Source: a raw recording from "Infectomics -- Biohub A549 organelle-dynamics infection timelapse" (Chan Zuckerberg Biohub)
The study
Live A549 human lung adenocarcinoma cells carrying fluorescent reporters are filmed over time on Mantis, a combined label-free and light-sheet microscope. With this marker the archive holds 45 dengue fields (MOI 5, five wells) and 9 uninfected control fields (one well).

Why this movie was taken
It is one field of a collection following organelles during infection, not chosen for what it shows, so it may be uneventful. Left panel: fluorescence, green = TOMM20 (mitochondria), magenta = pAL40 (viral infection reporter). The record does not explain how pAL40 works; from general knowledge, flavivirus sensors of this kind are anchored in the endoplasmic reticulum and move into the nucleus once cut by the viral protease. Right panel: label-free phase of the same field, one plane. 67 frames, 30 min apart, 4 to 37 h after infection (taking the archive's 'hours post perturbation' as the first frame); 0.227 µm per pixel. Virus was added before filming began. Fluorescence is a projection that may not span the cells' full depth, shown with gamma 0.7; the brightest parts can saturate. Bleaching, drift and focus were not corrected. Fields of one well may overlap.

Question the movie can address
Do the reporter's distribution, the mitochondria and the cells' appearance change during dengue exposure, and if so when and in which cells?

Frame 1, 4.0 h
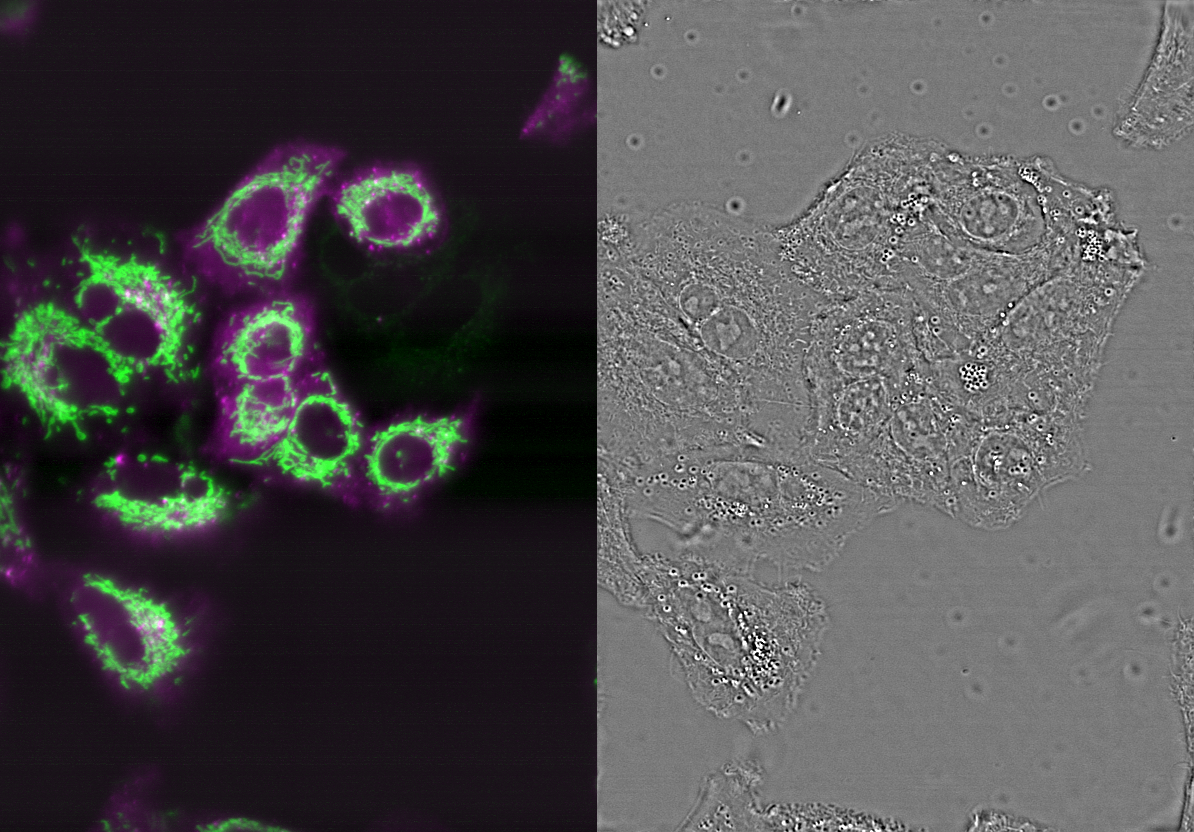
These are A549 lung epithelial-type cancer cells, spread flat in a small island with free edges. TOMM20, a receptor of the outer-membrane import complex, outlines their mitochondria, which fuse, divide and travel along microtubules while supplying ATP and antiviral signalling through MAVS. Dengue virus is known to enter by endocytosis, translate its RNA genome at the endoplasmic reticulum (ER) and remodel those membranes into replication sites. Its NS2B-NS3 protease would probably cut pAL40 and send the reporter into the nucleus, as in a published ER-anchored dengue reporter (PMC9640912), so the experiment asks which cells reach that stage, and whether their mitochondria change with it.

At 4 h, the cells look intact and well attached, with smooth-edged nuclei and clear nucleoli in phase. Mitochondria crowd around the nuclei, as long threads in the tapered upper-edge cell but shorter, thicker pieces in the large cells beside the island; with this variety so early, shape alone cannot indicate infection. pAL40 is mostly cytoplasmic with some bright puncta, and most nuclei are dark. Two upper cells have a nuclear haze, possibly reporter above or below the nucleus in the projection. Several island cells barely express either marker, so their infection cannot be read. Refractile droplets, probably lipid or vesicles, fill some cells. No cell yet shows convincing protease activity.

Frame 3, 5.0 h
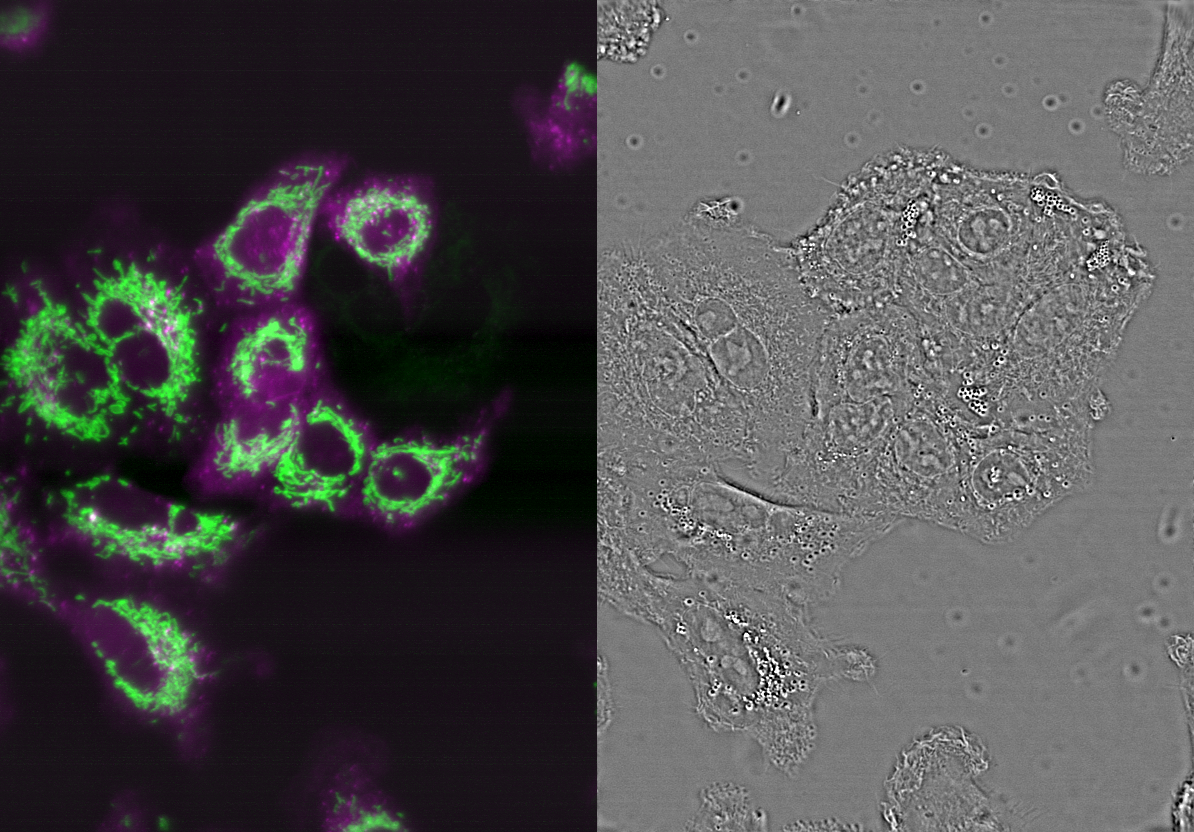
The cells are still mainly crawling and rearranging their contents, with no clear sign yet of viral protease. The lowest droplet-filled cell pushes out a rounded, ruffled lobe by 4.5 h that persists at 5 h. The upper neighbour on the far side of the gap forms a similar lobe, and another cell advances into the open space below with a folded leading edge. This is probably actin-driven protrusion, ordinary for A549 cells at free edges.

Mitochondria move within half an hour. Around the two close-set nuclei in the middle of the island, the mitochondrial ring opens into an arc and the network pulls apart, leaving a space filled with pAL40. Both nuclei remain intact in phase, and the haze overlaps them without filling a sharply bounded nucleus, so displaced mitochondria exposing ER-associated reporter is likelier than nuclear entry. The haze over the upper-edge cell's nucleus persists without a clear rise. Mitochondria remain threads and short rods, with no general fragmentation.

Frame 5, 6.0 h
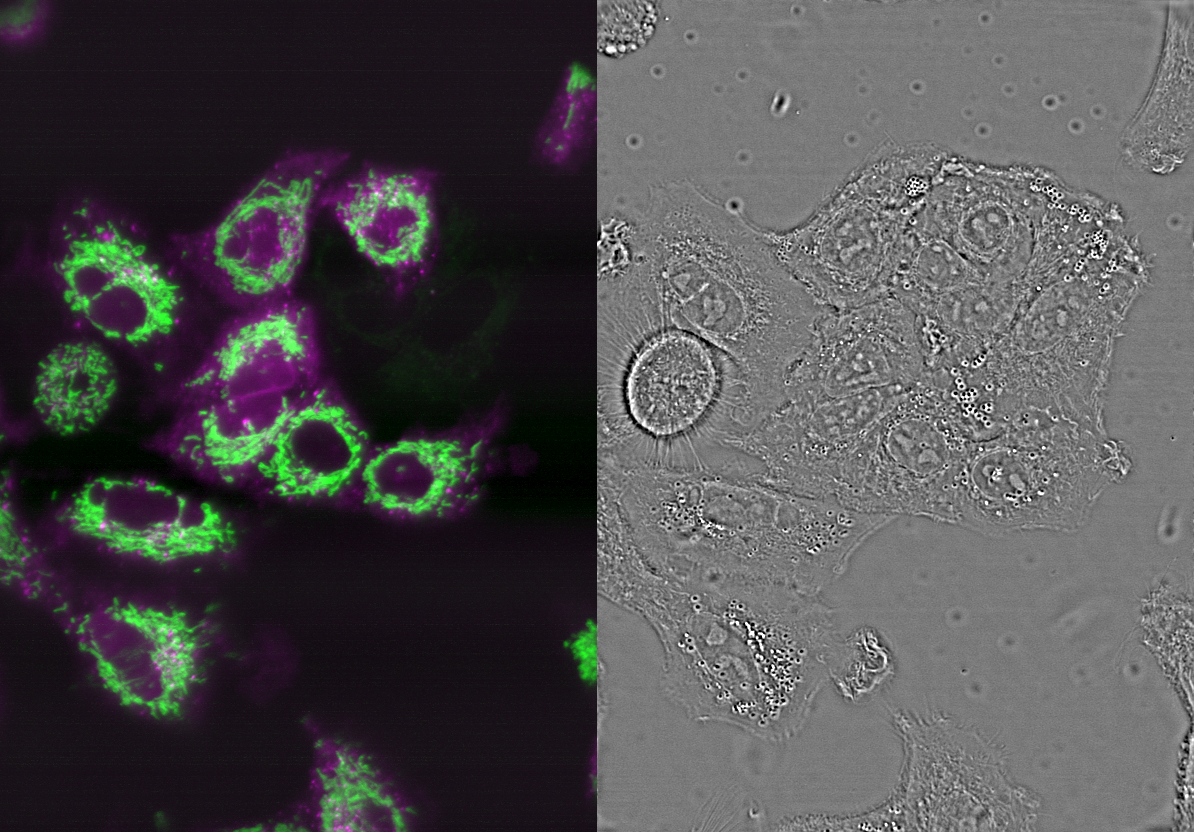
The large cell beside the island has rounded up, most likely to divide. At 5.5 h it is still flat, with some mitochondria radiating across its nuclear region; by 6 h it is a sphere tethered by radial retraction fibres. Its smooth, unblebbed outline favours mitosis over death, though chromosomes are unlabelled. Its mitochondria are now short pieces scattered through the cell. In other cells, CDK1 drives both rounding and DRP1-dependent mitochondrial fission, so this fragmentation need not be viral. Its neighbour's mitochondria draw in tightly around two nuclear spaces.

In the middle pair, mitochondria have moved to the outer sides of the nuclei, and a thin pAL40 line lies between them, probably ER or membrane at a cell-cell border. The haze over these nuclei is no brighter than the cytoplasm, so protease cleavage remains unproven. Elsewhere nuclei stay comparatively dark. The lowest droplet-filled cell loses its earlier lobe and ruffles anew, while the cell below advances, bringing its mitochondria along.

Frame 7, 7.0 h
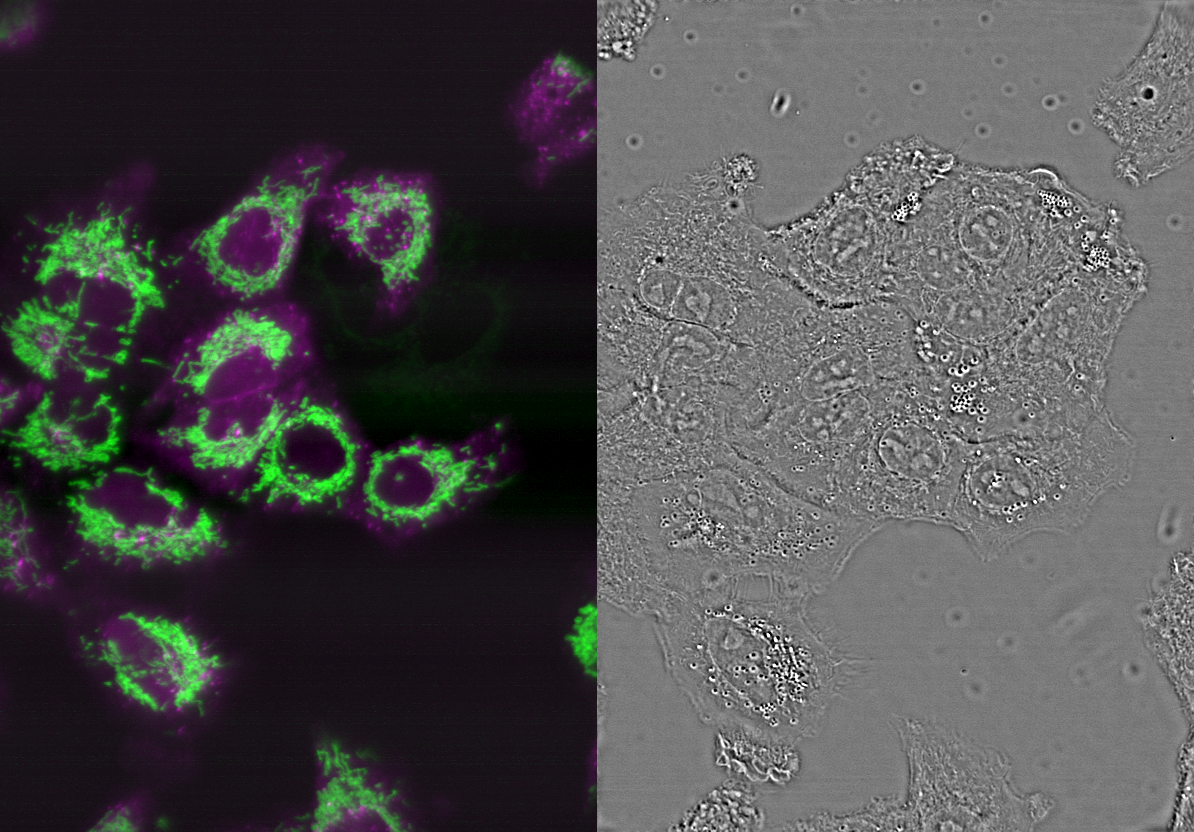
The rounded cell has completed division, confirming mitosis rather than virus-induced death. By 6.5 h it is replaced by two daughters that are already flattening, each with a share of the mitochondria. By 7 h both have smooth nuclei with nucleoli in phase, so their nuclear envelopes have probably re-formed. The scattered mitochondria have gathered beside each nucleus, fanning out from a centre in the upper daughter, as if microtubules were rebuilding from the centrosome. The fragmentation seen at 6 h was therefore most likely mitotic. The adjoining cell with two nuclear spaces relaxes its tight mitochondrial rings as the daughters spread against it.

pAL40 is not concentrated in either daughter nucleus. The haze over the middle pair and the upper-edge cell's nucleus persists, clearer in the latter as mitochondria leave its nuclear region, so unmasking remains likelier than cleavage. The lowest droplet-filled cell shifts its ruffling to its lower end, while the isolated cell above the island spreads broadly.

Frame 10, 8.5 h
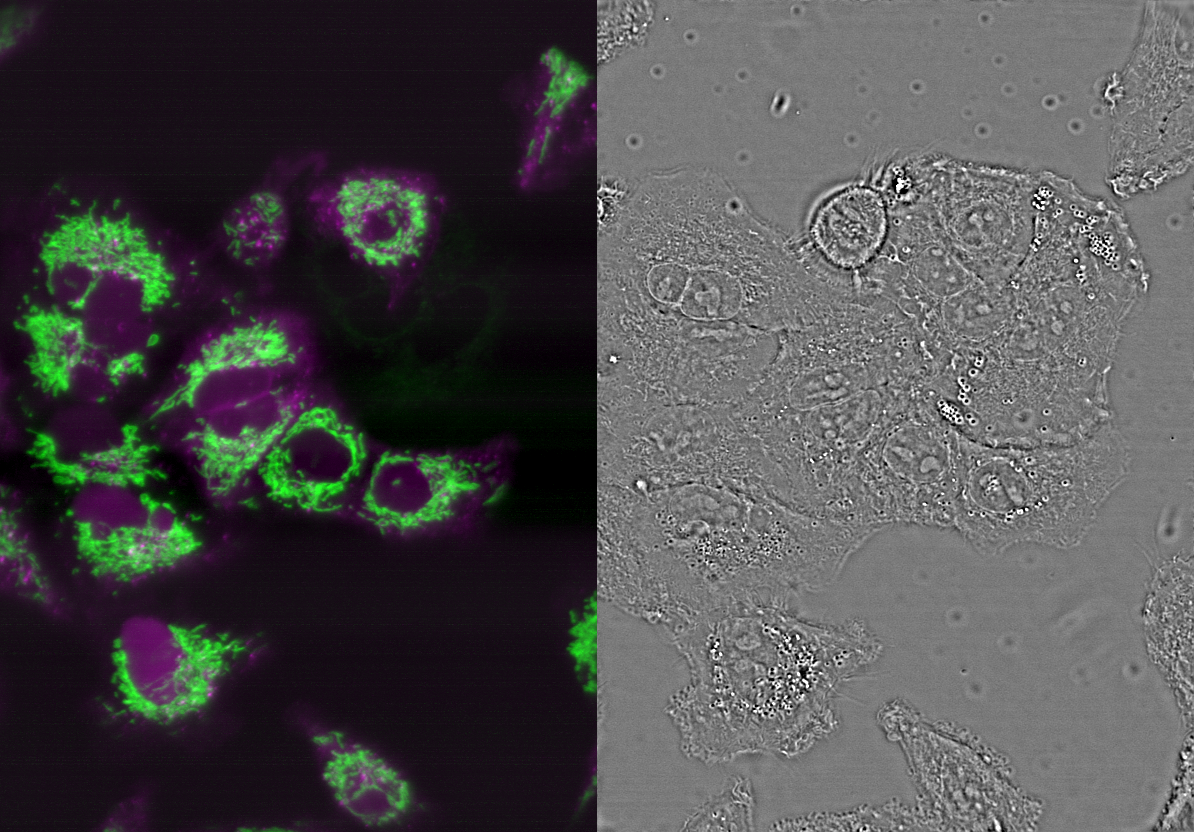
The two droplet-filled cells now give the first convincing sign of viral protease. In the lowest one, pAL40 builds up in the nucleus at each step from 7.5 h, until by 8.5 h it evenly fills a sharply bounded oval that matches the intact nucleus in phase and is about twice as bright as the cytoplasm. The droplet-filled cell above brightens in step, its nucleus already above its cytoplasm at 7.5 h, but with a weaker signal. Mitochondria shift aside in both and could unmask some signal, but would not explain the steady brightening. Probably NS2B-NS3, translated from the incoming genome, is cutting reporter off the ER. Their mitochondria stay dense and thread-like, and the lowest cell still ruffles, so protease activity precedes obvious damage here.

The middle pair keeps its haze without such filling. Meanwhile a hazy-nucleus cell on the island's upper edge rounds up by 8.5 h with retraction fibres and scattered mitochondrial fragments, probably entering mitosis. A cell below the island rounds by 7.5 h and respreads by 8.5 h, consistent with division, although no split is visible.

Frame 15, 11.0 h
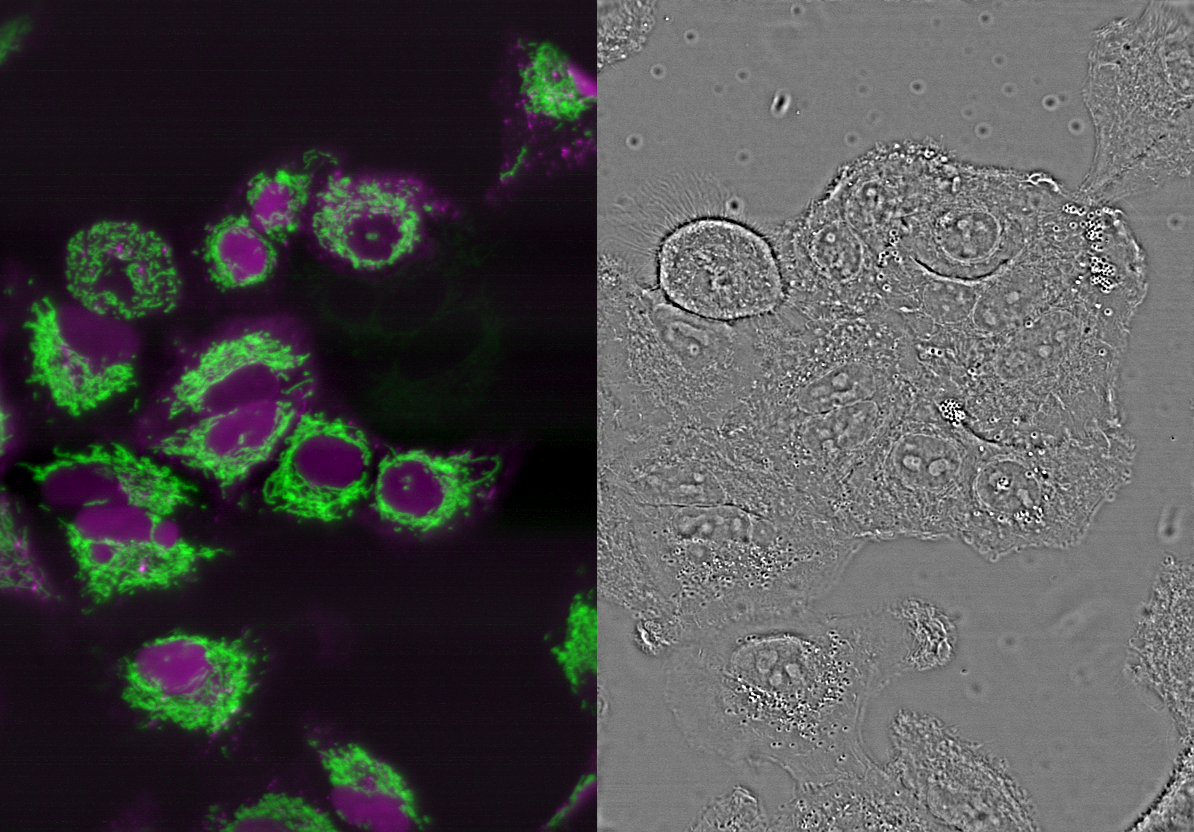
Viral protease activity appears in one island cell after another. The two nuclei along the lower island edge, dark at 8.5 h, pass their cytoplasm from about 9.5 to 10 h and are evenly filled by 11 h. Both droplet-filled cells stay bright, and the upper one now shows small round pAL40-filled bodies beside its nucleus, probably micronuclei or lobes. The middle pair splits in behaviour: its lower nucleus, no brighter than cytoplasm at 8.5 h, is about one and a half times as bright by 11 h, so unmasking no longer explains its haze, while the upper nucleus is still dimmer than its cytoplasm. The staggered timing probably reflects when each cell's own infection made enough protease; in another cell line carrying such a reporter, only dengue-exposed cells moved it to the nucleus (PMC9640912).

The upper-edge cell divides by 9 h. Both daughters' nuclei brighten through 11 h, well after respreading, so reporter trapped as the envelope re-formed would not explain the whole rise. The neighbour with two nuclear spaces, its nuclear reporter already raised, rounds abruptly between 10.5 and 11 h, with fragmented mitochondria and retraction fibres, probably entering mitosis. Elsewhere mitochondria remain threads, and reporter-positive cells stay attached, with no obvious damage.

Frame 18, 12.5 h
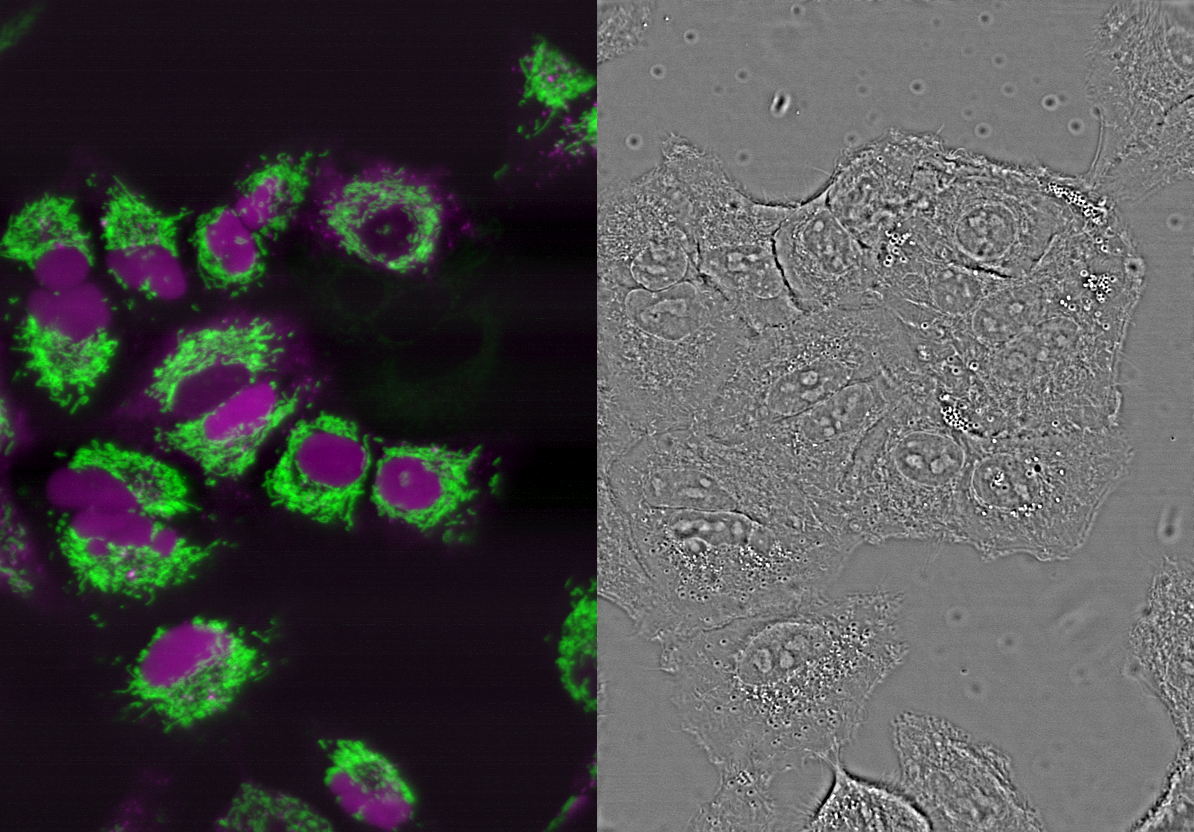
The rounded cell finishes mitosis, and protease-positive cells are clearly still able to divide. By 11.5 h two slender daughters have replaced it, their mitochondria regathered from scattered pieces into tufts with thread-like extensions; by 12.5 h both have flattened beside their neighbours. pAL40 is already in both daughter nuclei at 11.5 h and fills them evenly an hour later, probably as reporter cleaved before division is re-imported along with any newly cut.

Nuclear pAL40 otherwise holds or rises. The middle pair diverges: the lower nucleus reaches nearly three times its cytoplasm, while the upper is still no brighter than its own, so protease has probably not yet done much there. The rightmost cell of the upper edge, here called the uppermost island cell, is the other exception, its nucleus about half as bright as its cytoplasm. In the upper droplet-filled cell, the small round pAL40-filled bodies beside the nucleus persist.

At the bottom, another cell contracts into a thicker, sharp-edged shape at 12.5 h, perhaps entering mitosis. Elsewhere mitochondria remain threads and short rods, and cells stay attached.

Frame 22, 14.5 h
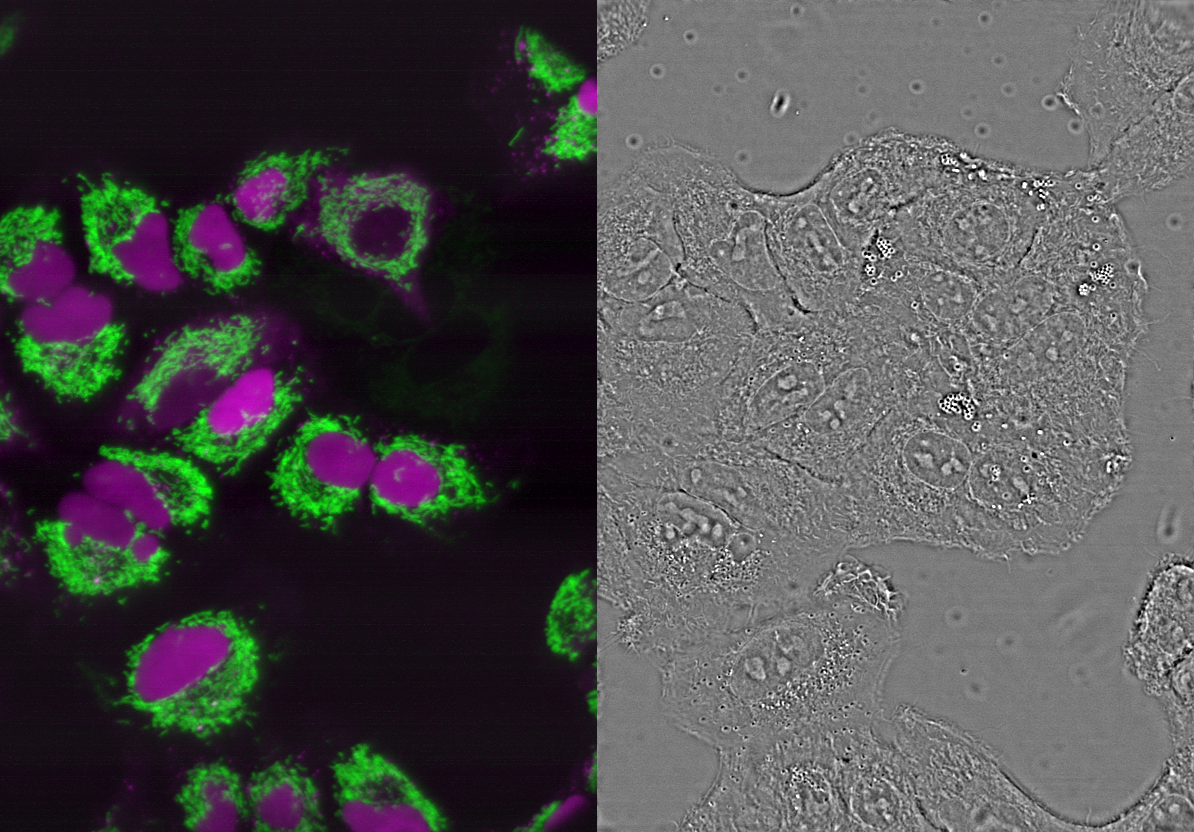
Protease-positive cells keep dividing and crawling while cleaved reporter accumulates unevenly between neighbours. The bottom cell that contracted at 12.5 h was indeed in mitosis: two rounded daughters sit side by side by 13 h and flatten by 14.5 h, each with a share of mitochondria. Both nuclei contain pAL40, but the mother's nuclear signal was not clear, so this could be reporter cut before, during or after division. A cell at the right edge also rounds around 13 to 13.5 h and partly respreads, probably in mitosis, though the field cuts it off.

In the middle pair, the lower nucleus brightens steadily while its cytoplasm dims, as expected if ER-held reporter is being cut loose. Its upper neighbour barely changes, its nucleus no brighter than its cytoplasm, and the uppermost island cell's nucleus stays dim within reporter-containing cytoplasm. These two may be uninfected, or their infection delayed or restrained. The upper droplet-filled cell keeps its pAL40-filled side bodies.

Mitochondria remain dense threads and short rods, and the lowest droplet-filled cell throws up a large ruffle at 14.5 h, so there is still no evident cytopathic damage.

